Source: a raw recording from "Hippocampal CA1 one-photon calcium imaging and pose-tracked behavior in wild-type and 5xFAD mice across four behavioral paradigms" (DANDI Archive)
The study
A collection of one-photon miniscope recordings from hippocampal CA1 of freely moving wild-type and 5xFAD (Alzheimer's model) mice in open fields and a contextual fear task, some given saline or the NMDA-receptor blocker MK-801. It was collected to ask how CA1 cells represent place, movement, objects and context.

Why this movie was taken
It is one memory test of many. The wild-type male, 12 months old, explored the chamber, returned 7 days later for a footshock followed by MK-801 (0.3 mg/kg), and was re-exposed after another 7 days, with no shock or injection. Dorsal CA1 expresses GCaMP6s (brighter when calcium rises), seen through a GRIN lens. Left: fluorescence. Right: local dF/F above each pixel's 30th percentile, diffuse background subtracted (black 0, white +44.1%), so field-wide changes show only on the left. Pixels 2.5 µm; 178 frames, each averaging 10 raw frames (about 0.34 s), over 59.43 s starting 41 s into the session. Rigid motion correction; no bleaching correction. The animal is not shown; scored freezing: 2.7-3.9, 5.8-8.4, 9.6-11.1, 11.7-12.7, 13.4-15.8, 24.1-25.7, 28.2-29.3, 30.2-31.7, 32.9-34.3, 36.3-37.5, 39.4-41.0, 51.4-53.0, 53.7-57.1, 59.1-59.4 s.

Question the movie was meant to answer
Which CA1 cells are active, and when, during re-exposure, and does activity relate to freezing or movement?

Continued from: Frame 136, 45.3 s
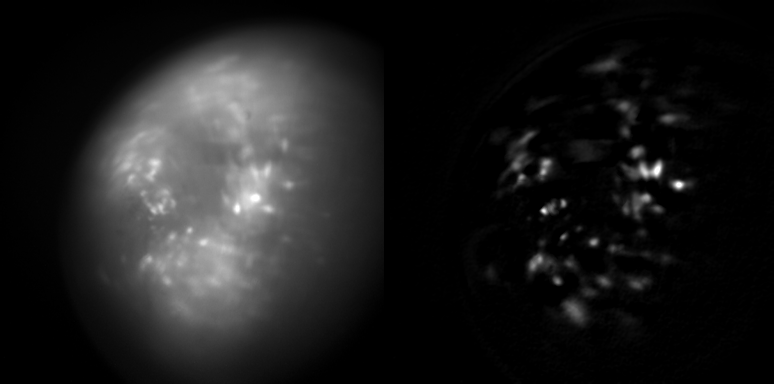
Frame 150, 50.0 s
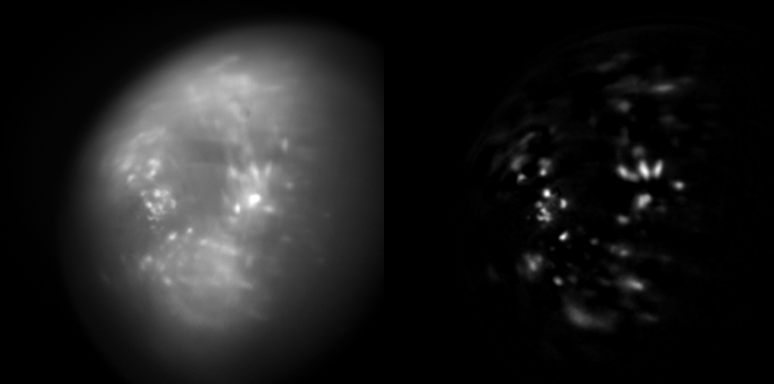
CA1 hands activity around its local clusters while the mouse is not scored as freezing. Across the dark patch, the two active members of the trio saturate dF/F together from about 45.7 s. An elongated source on the side facing the patch then surges between 46.7 and 47.3 s. Its brightest end lies where the upper edge neuron fired near 5 s, with an arm reaching toward the trio, so that neuron, perhaps overlapping the weak third member, has probably been reused. This lag again favours separate cells, perhaps sharing input. By 50.0 s the middle member has lost little signal, whereas the other two have lost about a third, as expected of slow GCaMP6s decay with differing residual firing.

Below the tight group, a soma surges between 47.7 and 48.0 s, probably in a burst, while the small soma below the patch loses calcium. Below the trio, a soma strengthens and a neighbour emerges by 48.0 to 48.3 s as the finger-like segments fade. By 50.0 s several spots in the tight group have reactivated, also in raw fluorescence, but arc-like outlines nearby mean a focus shift may contribute.

No freezing boundary falls here, so this turnover needs none; movement or place input remains possible but untested.

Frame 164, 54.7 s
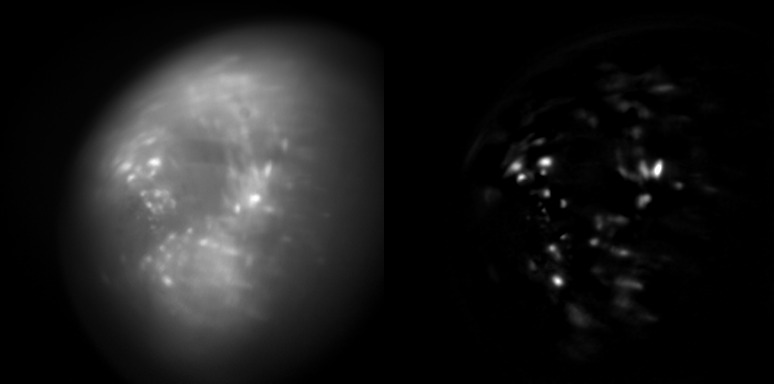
Around the freezing onset at 51.4 s, CA1 recruits neurons on both sides of the dark patch while most of the tight group clears calcium. In the branch-tip cluster near the lens edge, a source that was active near 25 s climbs from 50.7 s, before the bout, and is close to its peak by 51.4 s; its neighbour follows, rising until about 52.7 s. Between 52.0 and 52.4 s, a soma above the tight group and nearer the patch surges, then saturates dF/F by 52.7 s. From 51.7 s the trio member farthest from the patch climbs to saturation while the middle one holds and the patch-side one fades. That divergence favours a burst in a separate cell. The cells on both sides may share input, but a smooth disc in the patch from 51.0 to 53.1 s means a focus shift may add to weaker changes.

The first source rose too early to be triggered by freezing onset. The later surges follow onset closely enough to fit freezing-related recruitment, yet earlier bouts showed no consistent pattern. They persist through the 53.0 to 53.7 s pause, partly perhaps by slow GCaMP6s decay. Two lower somata strengthen by 54.7 s, a second into the next bout.

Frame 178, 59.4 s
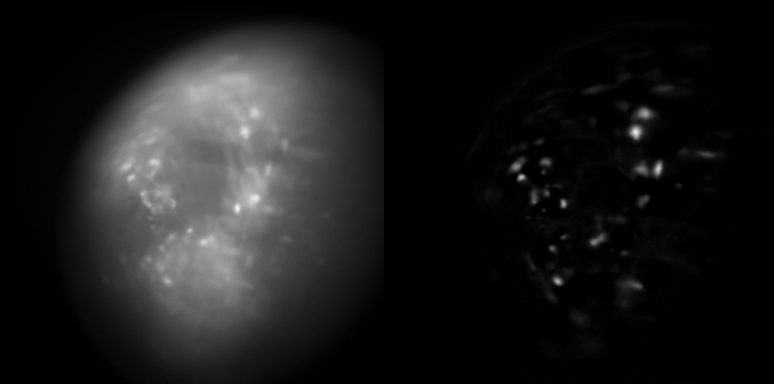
CA1 reuses two neurons of the upper cluster in turn, farther up the dark patch's far edge above the trio, while most of the cells that surged near 52 s clear calcium. The soma that saturated near 12 s brightens again by 55.4 s, changes little, then climbs by 57.1 s to near dF/F saturation at 57.8 s. This stepwise rise suggests at least two bursts. Its upper neighbour, also active near 12 s, emerges from about 58.1 to 58.4 s and strengthens to 59.4 s. Both gain raw fluorescence, and the lag favours separate cells. The soma above the tight group that surged near 52 s fades markedly and the brightest trio member more slowly.

The tight group partly reactivates from 56.4 s, and an inner spot strengthens by 58.8 s. However, its hollow outline, and a curved streak lower down, mean a focus shift may contribute.

The first soma's initial rise falls within freezing (53.7 to 57.1 s) and its second straddles the end of that bout, whereas its neighbour rises in the pause before the 59.1 s onset. Across this minute, CA1 recruits cells in both states without a consistent common switch; linking individual cells to freezing or movement needs more bouts and tracked position.

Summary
CA1 neurons fire sparsely because excitatory input and local inhibition select a few cells at a time. Their bursts admit calcium, which GCaMP6s reports quickly but clears slowly; here signals took about 4 s (median) to halve. Throughout this minute a changing minority of cells was active. A diffuse lower source rose over the first 3 s, held dF/F at saturation from about 2.7 to 5 s, then faded. The tight group surged at 9.7 to 10.4 s together with sources above and across the dark patch, the most synchronous moment, followed by upper neurons near 12 s and a lens-edge pair at 14 to 16 s. By 20.5 s a cluster at the tight group's branch tip and a neuron with a process at the patch edge were bright. A soma beyond the patch fired repeatedly and saturated by 33.6 s. Neighbouring neurons across the patch, the trio, fired in sequence at 39.3 to 40.6 s, and members strengthened again near 45 and 52 s. The upper neurons of 12 s rose again in turn at 55 to 59 s. Activity moved between cells, and many sites were reused, without an abrupt rise or shutdown of the visible population.

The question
The movie answers this partly. It shows which sources are active and roughly when, best at 10.4, 20.5, 33.9, 40.6, 52.4 and 57.8 s. Its relation to freezing is suggestive at most. Pooled over sources, new rises began about 1.6 times as often per second during freezing as outside it (3.6 against 2.3), and only three of 166 began in the first 0.7 s after a bout ended. However, the ratio varies from 1.3 to 1.8 with the detection threshold and exceeds chance only at some settings. In two other wild-type mice in the same test it was above one in one and below one in the other. The number of rises did not follow body motion in 2 s bins (r = 0.09), and position is unknown. Single cells show no fixed rule: the soma beyond the patch burst near 21 and 26.5 s outside freezing, at 32.6 s just before a bout and at 40 s within one. Slow decay carries signal across bouts, and recurrent focus changes blur weak signals. One animal without a control says nothing about the earlier MK-801.

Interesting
1. The trio's members are active together but separately: they lag one another at 39.3 to 40.6 s, and near 45 s one climbs as its neighbour falls. They may share input but differ in tuning. I am moderately confident they are separate cells. Source extraction, circularly shuffled event times and tracked position across sessions would test shared recruitment.

2. The lower source changes over seconds and lacks a soma outline (0 to 8.7 s). It could be neuropil, deep pyramidal cells, interneurons or glia, since the CAG promoter is not neuron-specific. I am fairly confident the signal is calcium, given its gradual decay, but unsure of its origin. Two-photon depth imaging with cell-type-restricted GCaMP could identify it.

3. The tight group stays bright in raw fluorescence throughout, yet its parts reactivate piecemeal (14 to 16 s, 25 to 28 s). It may contain several strongly labelled neurons, dendritic branches with local events, or glial processes. I favour several cells, with moderate confidence. Sparse labelling with faster, higher-resolution imaging, then histology, would distinguish these.

